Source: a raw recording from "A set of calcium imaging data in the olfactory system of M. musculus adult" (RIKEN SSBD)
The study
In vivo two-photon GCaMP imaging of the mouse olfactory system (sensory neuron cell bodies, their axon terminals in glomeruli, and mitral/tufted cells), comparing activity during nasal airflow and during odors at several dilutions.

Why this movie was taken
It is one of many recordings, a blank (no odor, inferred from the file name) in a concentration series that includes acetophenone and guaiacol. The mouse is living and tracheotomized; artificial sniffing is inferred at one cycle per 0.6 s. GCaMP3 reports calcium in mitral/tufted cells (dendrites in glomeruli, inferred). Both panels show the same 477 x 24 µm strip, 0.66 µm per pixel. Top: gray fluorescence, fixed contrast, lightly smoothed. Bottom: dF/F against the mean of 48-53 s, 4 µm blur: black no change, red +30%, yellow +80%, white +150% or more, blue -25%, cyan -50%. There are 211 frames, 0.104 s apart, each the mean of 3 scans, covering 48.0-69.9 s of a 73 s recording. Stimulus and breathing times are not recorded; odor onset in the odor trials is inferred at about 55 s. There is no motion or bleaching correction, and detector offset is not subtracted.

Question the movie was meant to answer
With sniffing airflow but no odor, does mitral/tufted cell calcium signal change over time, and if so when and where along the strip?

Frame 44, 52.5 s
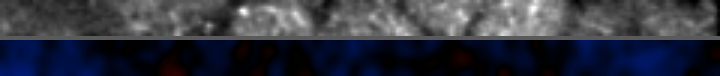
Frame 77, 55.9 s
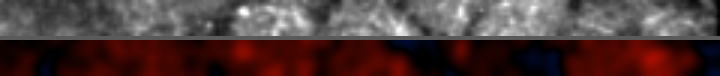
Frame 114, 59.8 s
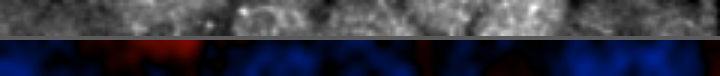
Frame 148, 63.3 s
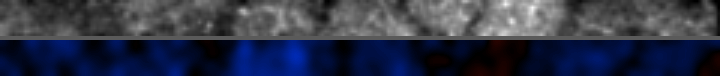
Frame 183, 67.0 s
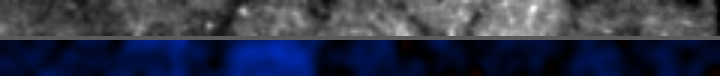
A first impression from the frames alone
Two glomerular groups change level in opposite directions for about 6 s in a nominal blank. Seen: from about 55.9 to 62 s the large glomerulus stays above its 48-53 s average, while the far-end pair sinks until even its peaks are below average. Both then revert within about a second. Neighbouring tissue changes in opposite directions without sliding, which argues against bleaching or a whole-tissue shift. According to the notes, acetophenone trials from this strip excite and suppress the same glomeruli. Inference: a trace of acetophenone, or a flow change at the valve, recruits lateral inhibition of the pair. If it is odor residue, this trial is not a clean zero-odor control. If it is flow, the blank itself evokes a structured map.

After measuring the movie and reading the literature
Possible stimulus-like response in one "blank" trial
In one mouse smell-center recording labelled as no-odor, one patch of tissue brightened while two nearby units dimmed for about five seconds, at the time odor is given in other trials, so this blank may not be clean, though with one blank neither the cause nor repeatability can be tested.

First, what is missing. Only one blank could be opened, with no valve or flow record, no trial order and no weak acetophenone dilution. The cause of the event is therefore untested.

What is seen, in 1 of 1 blank: for about five seconds mitral/tufted calcium in different glomeruli moved in opposite directions. Tissue left of the rounded glomerulus brightened by about 7%, mostly at the strip's upper edge, while the two far-right glomeruli sank by up to 9%. The contrast is 9-16% in 8 of 8 bins and at most 5.3% in the 20 bins before 53 and after 63 s. The pair was first excited, at 55.7 s, and recovered within 0.3 s with a rebound. The gray panel agrees, and motion, bleaching, blur and averaging are poor explanations.

The margin over spontaneous activity is smaller than it looks. When any two regions may be chosen, this same trial has opposed steps of up to 11.5% before the window, against 16.2% for the event; the event exceeds 7 of 7 such comparisons. The pair also began rising about 2 s before the inferred onset, and the excerpt is only 22 s long. I leave 20% for spontaneous drift.

The better reading is a response to something in the stimulus window. Acetophenone suppresses the same pair over nearly the same period in 2 of 2 trials, with a similar fast rebound, and guaiacol excites it in 2 of 2. But acetophenone residue does not explain the rest well: without the pair, the strip maps match weakly or not at all (r 0.43 to -0.38), and the structures that stay active longest after acetophenone respond little. Solvent vapor or a change of background air fits as well. A flow change is possible too: the sniff-locked swing fell in the left end and the pair, though not in 5 of 7 regions, and acetophenone also reduces the left end's rhythm.

Lateral inhibition is not shown. Published imaging ties most suppression to reduced glutamate input (PMC8059884). The nearest opened work, PMC6597857, already reports clean-air responses and incomplete odor clearance; only the 5-s opposed layout is left as new. The source paper could not be read.

The practical advice is modest: do not treat this one trial as a clean zero-odor control until valve times and repeat blanks are checked.

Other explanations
1. Acetophenone trace (25%). For: the pair, and partial overlap of the excited territory. Against: the long-lasting acetophenone structures respond little, and the strip match is weak without the pair. Missing test: weaker dilutions.

2. Solvent or background-air change removing tonic drive (25%). For: suppression of about -9 to -10% against -12 to -14% in acetophenone, without strip-wide excitation. Against: nothing shows what the channel carries.

3. Mislabelled trial or other weak odor (10%). The blank label is inferred from the file name. Guaiacol residue itself is unlikely (<3%, within this figure): its most sensitive region, the left end, does not rise, and the pair goes the wrong way.

4. Flow or pressure change (17%). For: sniff-locked swing falls in 2 of 7 regions, left end 12.1 to 9.8% (p 0.004) and pair 11.4 to 8.8% (p 0.002), permutation of cycles, uncorrected and treating cycles as independent. Against: unchanged in 5 of 7, including the rounded glomerulus. Acetophenone also reduces the left end's rhythm in 2 of 2 trials, so this does not separate flow from odor. Missing test: flow trace.

5. Spontaneous drift (20%). For: opposed steps up to 11.5% in this trial; rise before onset; one trial. Against: size, and the time of the fast recovery.

6. Optics, bleaching, motion, display or splicing (3%). Against: opposite signs, reversal, shifts <=0.15 px, gray panel agrees. The top-edge brightening may include out-of-plane light from a neighbor.

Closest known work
Nearest, PMC6597857 (opened in passages): GCaMP6f in mitral and tufted cells with artificial inhalation. Same: excitation (9.5% of superficial tufted cells) or suppression by clean air, and small post-odor transients put down to incomplete clearance. Differs: per-inhalation responses, not an opposed level map lasting 5 s in a nominal blank. What is left as new is only that duration and opposed layout, in 1 of 1 blank.

PMC8059884 (opened in passages): mitral/tufted suppression nearly always accompanied by reduced glutamate input. Differs: odor-evoked.

PMC6367436 (opened in passages): strong lateral inhibition scarce (about 5% of surrounding glomeruli), weak inhibition more common. Differs: optogenetic, spiking.

PMC9352350 (opened in passages): empty and solvent controls, and washing of eductors against contamination. Differs: sensory input.

PMC3578271 (opened in passages): ON, OFF and inhibited juxtaglomerular neurons. Differs: cell type, real odor.

PMC5517565 (opened in passages): nothing relevant in the passages found.

Search openings only: PMC3027679 and PMC3398873, flow rate reshapes bulbar responses; PMC6397952, responses to concentration change.

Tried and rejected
- Withdrawn from my first draft: that the left end's sniff rhythm is unchanged (it falls, p 0.004), and that no pre-odor stretch comes close (11.5% against 16.2% when regions are chosen freely).
- Strip-wide acetophenone match as evidence: rejected, mostly carried by the pair.
- Bleaching, motion, repeated frames, saturation: measured, unlikely.
- Guaiacol residue: rejected by place and sign.
- Identity of the bright patch with the long-lasting acetophenone bulge: not supported, peaks 5-50 display pixels (3-33 um) apart.
- File numbers as trial order: not used; may be sorted by label.
- Processing as a source: the 4 um blur and the 3-scan averaging cannot create a 5-s change of opposite sign in separate glomeruli. The 48-53 s baseline sets zero, so the sign of 'above' or 'below' depends on it, but the steps in and out do not. The 48-69.9 s excerpt hides earlier drift, so how often such events occur is unknown.

